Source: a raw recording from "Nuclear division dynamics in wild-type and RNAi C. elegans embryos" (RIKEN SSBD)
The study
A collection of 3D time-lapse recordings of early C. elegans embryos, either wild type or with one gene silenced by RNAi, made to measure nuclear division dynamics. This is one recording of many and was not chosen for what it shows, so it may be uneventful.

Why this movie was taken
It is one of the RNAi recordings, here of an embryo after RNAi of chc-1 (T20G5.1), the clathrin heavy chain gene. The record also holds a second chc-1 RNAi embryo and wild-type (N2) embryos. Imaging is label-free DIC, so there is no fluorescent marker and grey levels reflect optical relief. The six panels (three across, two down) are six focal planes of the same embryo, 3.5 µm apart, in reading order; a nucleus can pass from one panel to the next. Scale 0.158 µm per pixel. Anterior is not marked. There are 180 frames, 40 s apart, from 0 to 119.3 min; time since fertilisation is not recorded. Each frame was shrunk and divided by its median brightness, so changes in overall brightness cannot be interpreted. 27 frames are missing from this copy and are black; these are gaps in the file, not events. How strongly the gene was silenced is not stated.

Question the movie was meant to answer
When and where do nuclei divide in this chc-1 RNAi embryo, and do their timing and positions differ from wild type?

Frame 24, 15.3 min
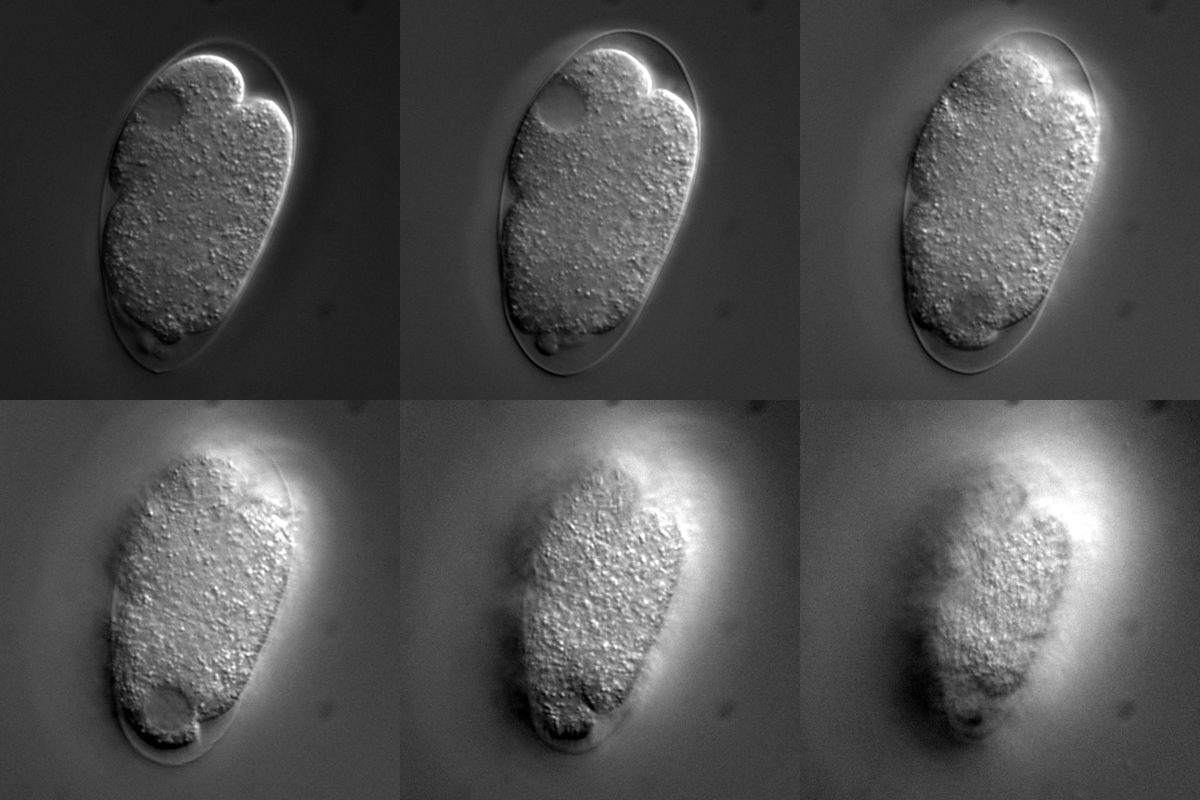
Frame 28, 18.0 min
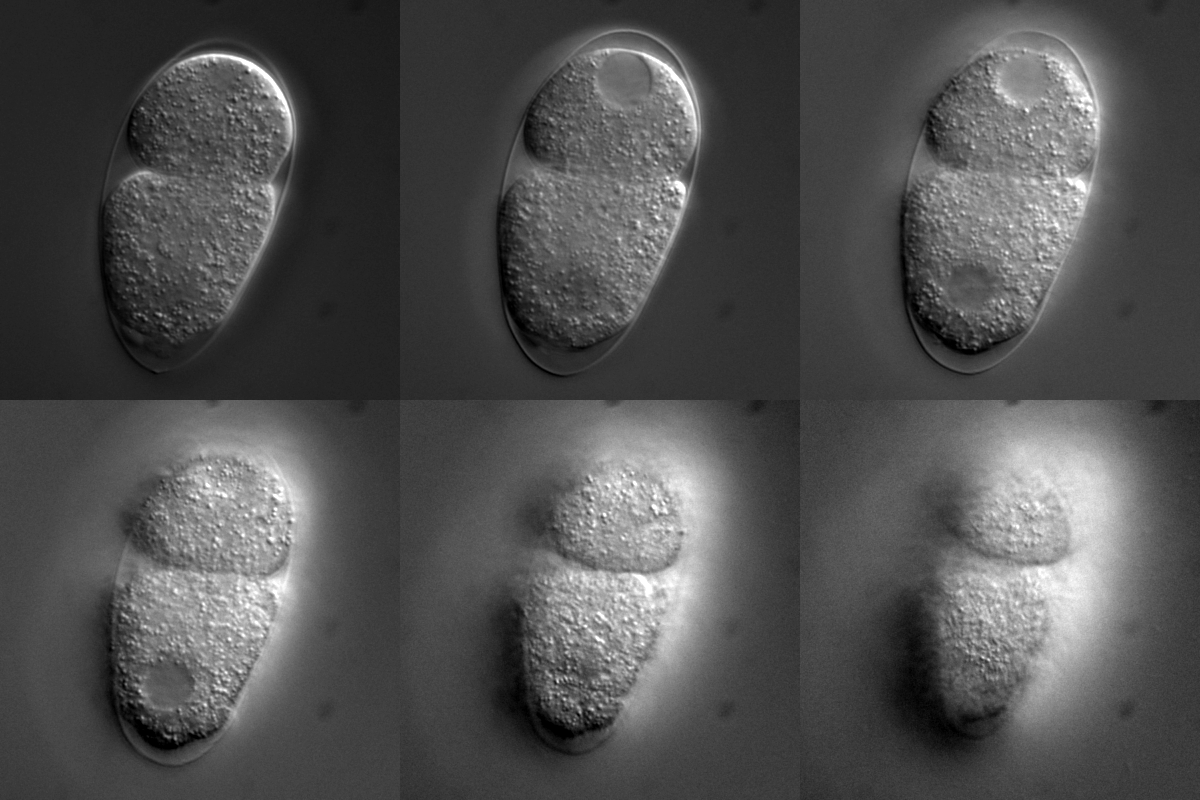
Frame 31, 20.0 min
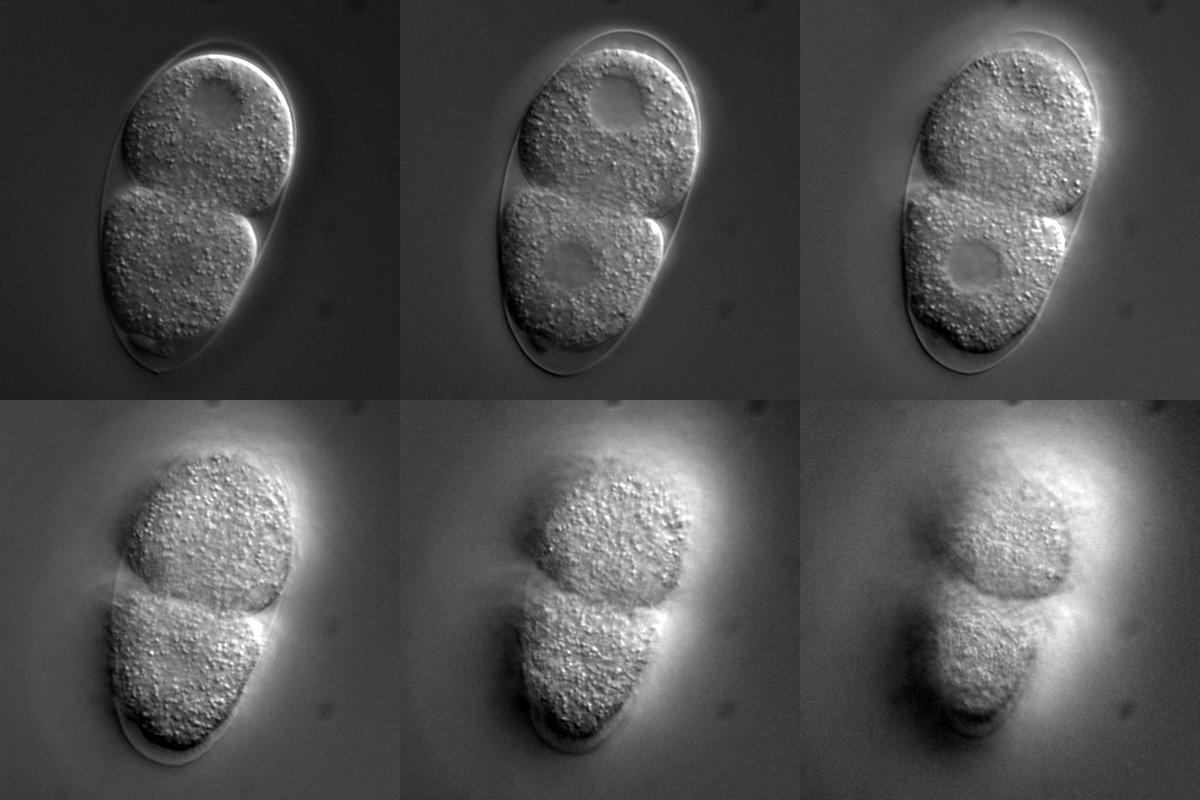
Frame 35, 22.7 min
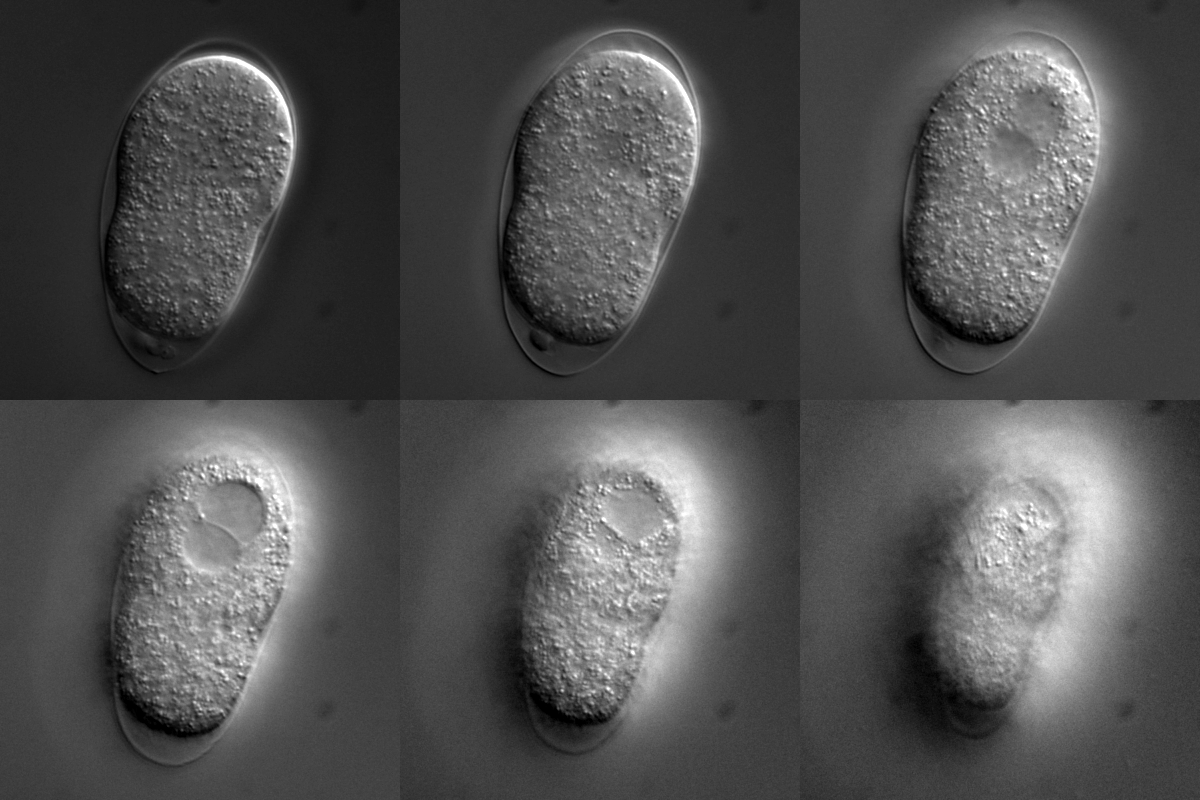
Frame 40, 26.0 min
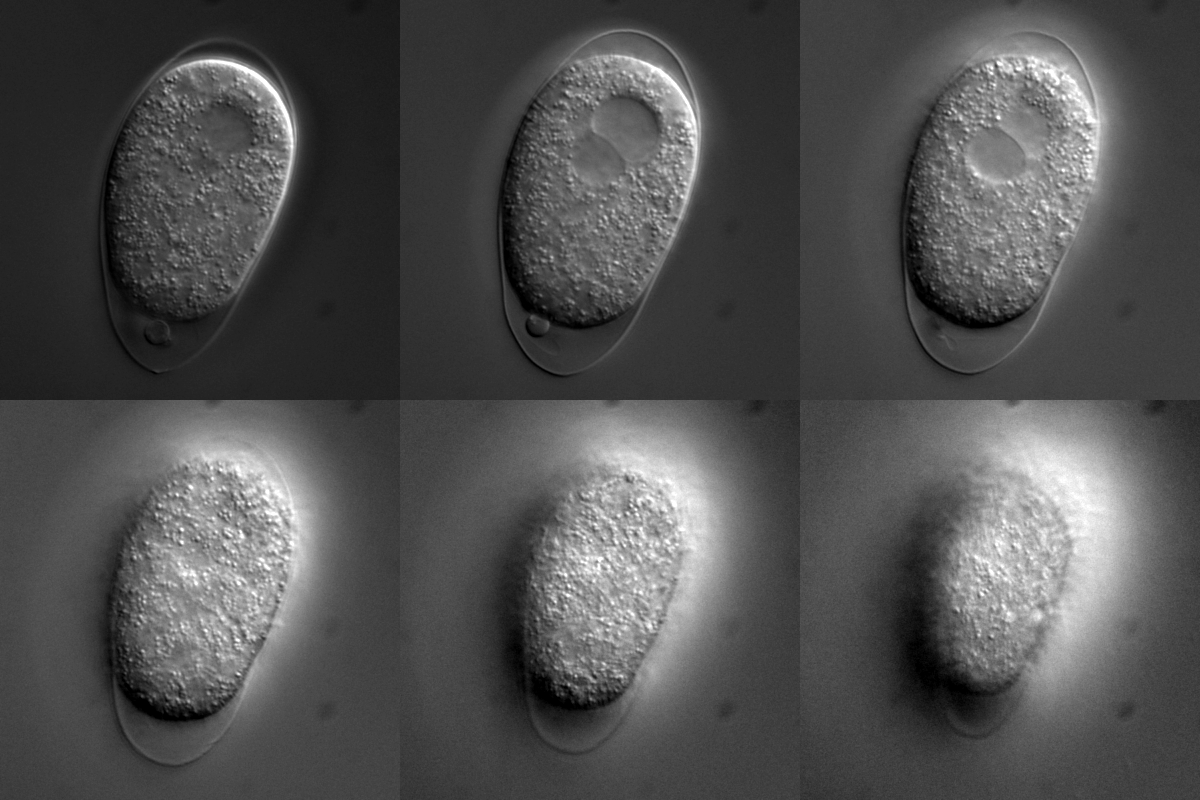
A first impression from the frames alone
Pronuclear pair plunges and rebounds in depth with little sideways displacement, which disfavours simple rolling. Seen: the paternal pronucleus goes from the first plane (21.3 min) to about the fifth (22.7 min). The pair is back in the second and third planes at 23.3 min and the first two by 24.0 min. Its position across the cell is similar in the deep frame (22.7) and the intermediate frame (23.3). Inference: rolling about the long axis would carry an off-axis object round an arc, so it should swing toward one flank at intermediate depth. Such a swing is not evident, and the polar-body candidate keeps its depth. This favours a real internal movement, driven either by cytoplasmic flow as the furrow opens or by weakly anchored asters. Published chc-1 RNAi work reports excess centrosome movement attributed to low cortical tension. The excursion comes just as the constriction relaxes, so flow through the neck is a serious alternative to an aster effect.

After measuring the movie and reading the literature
Sperm nucleus dives and rebounds as furrow relaxes
In one clathrin-depleted worm zygote (1 of 1 film covering this moment), the sperm nucleus moved about 11 µm deeper and 5 µm sideways in 80 seconds and returned within another 80 seconds as it met the egg nucleus; the cause is untested, a partial roll of the cell is disfavoured but not excluded, and no control film covers this stage.

What cannot be tested comes first. No other film covers pronuclear meeting (0 of 5), granules cannot be followed between frames, and centrosomes are invisible. So the cause, any link to clathrin, and whether wild type does the same are all unknown. Everything below is one event in one embryo.

In the worm zygote the egg pronucleus crosses to the sperm pronucleus, they meet in the posterior half, and the pseudocleavage furrow relaxes as they do. This embryo shows all of that. Anterior is inferred to be at the bottom, from the polar bodies and the migrating female pronucleus.

The depth excursion is seen. Between 21.3 and 22.7 min the male pronucleus goes from plane 1.2 to plane 4.3, about 11 µm deeper, and by 24.0 min it is back at plane 1.5. Its 4-8 µm steps mostly exceed the 1-4 µm steps before and the 1-2.5 µm steps after. Eggshell features in the best-resolved planes keep their focus and the frame does not shift; the posterior outline is steady in planes 1-4. In the first interval the male drops 7 µm while the female hardly changes depth, which a focus error could not produce.

Two parts of the description are wrong. It is not a joined pair throughout: the male begins the dive while the female is still travelling 13 µm to reach it. And there is sideways displacement, 5 µm out and 3.5 µm back; the first reader compared the two frames in which it happens to be equal.

The argument against rolling is therefore weaker than claimed. A fit of a rigid roll to both nuclei fails if depth is good to half a plane (p=0.002-0.007; true simulated rolls pass 19 of 20 times), but passes if depth is only good to one plane (p about 0.5). The male alone fits a roll at half-plane error (p=0.11), although only with a turn of roughly half a revolution in 40 s. Quiet-frame scatter of 0.1 plane or less favours the better precision. I put internal movement at 75% and roll at 20%.

The mechanism is inferred. The furrow opens and the anterior end leaves the shell in the same frames, which suggests cytoplasmic displacement; aster pulling or sliding is the main rival. The closest study opened tracks these nuclei in 3D along the long axis, gives forces that make the female's speed here ordinary, and says contraction-driven flow has ceased at meeting, which counts against flow. What it leaves as new is one transverse excursion. The dataset's paper and the chc-1 paper were not found, so "not found in print" reflects a limited search.

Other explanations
1. Aster or cortical pulling or sliding on the male-aster complex: about 30%. For: the male moves before the female changes depth. Against: centrosomes invisible; pull from the female is mainly along the long axis and does not explain a dive away from it.
2. Whole-cell or whole-contents roll about the long axis: about 20%, alone or as a main part. For: a 5 µm right-hand swing exists; the male path alone fits a roll at half-plane error (p=0.11). Against: both nuclei together do not (p=0.002-0.007). The polar body in the shell gap is no test, since it need not turn with the cell. A partial roll plus internal movement is not excluded.
3. Focus step or shuffled planes: under 3%. Against: shell matching in planes 1-2, and the female hardly changing depth while the male drops 7 µm (f33-34).
4. Sampling: 40 s frames, 3.5 µm planes and planes taken one after another (interval unknown) distort the path and could miss turning points. They could produce apparent departures from a circle, but not the presence of both nuclei in planes 3-5 at f35 and planes 1-2 at f37.
5. Normal behaviour at pronuclear meeting, unrelated to RNAi (this concerns causation by RNAi, not mechanism): as likely as not; no control.

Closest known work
Nearest opened: PMC5838244 (opened in passages), 3D DIC tracking of the male-aster complex and female pronucleus in zygotes. Same: acceleration, then meeting in the posterior half; fast phase about 50 s; peak pull of about 50 pN over drag of about 130 pN s/µm implies about 0.4 µm/s (my division), so the female's 0.33 µm/s here is ordinary. It also states that contraction-driven flows have ceased at meeting, which counts against a flow cause. Differs: passages read treat long-axis positions; no transverse excursion. Left as new: one transverse there-and-back excursion of about 11 µm in depth at meeting.
PMC2323969 (opened in passages): the wild-type pseudocleavage furrow relaxes as the pronuclei meet in the posterior half, so the timing coincidence is normal; no depth movement in passages read.
PMC6803361 (opened in passages): rotational cortical flow in compressed zygotes, but during cytokinesis.
PMC3335856 (opened in passages): RAB-5 and polarity, CHC-1 as a cortical marker; no chc-1 RNAi pronuclear movement in passages read.
The chc-1 RNAi paper on excess centrosome movement and low cortical tension was searched for and not returned; an unopened lead from memory.

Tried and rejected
- 3D block matching of granules: median best NCC 0.39-0.42, the same for successive and distant frame pairs, including quiet pairs. No power at 40 s; says nothing for or against flow.
- Automatic furrow-neck width: mask filled across the furrow; discarded. Furrow timing is by eye from a check.
- Outline area with a local threshold suggested a depth shift; biased by the nucleus and replaced by a fixed threshold.
- Dust-spot focus test: all planes match equally.
- Constant-radius and free-circle checks looked decisive against rolling but ignored depth error; replaced by the noise-aware fit with positive control, which weakened the claim.

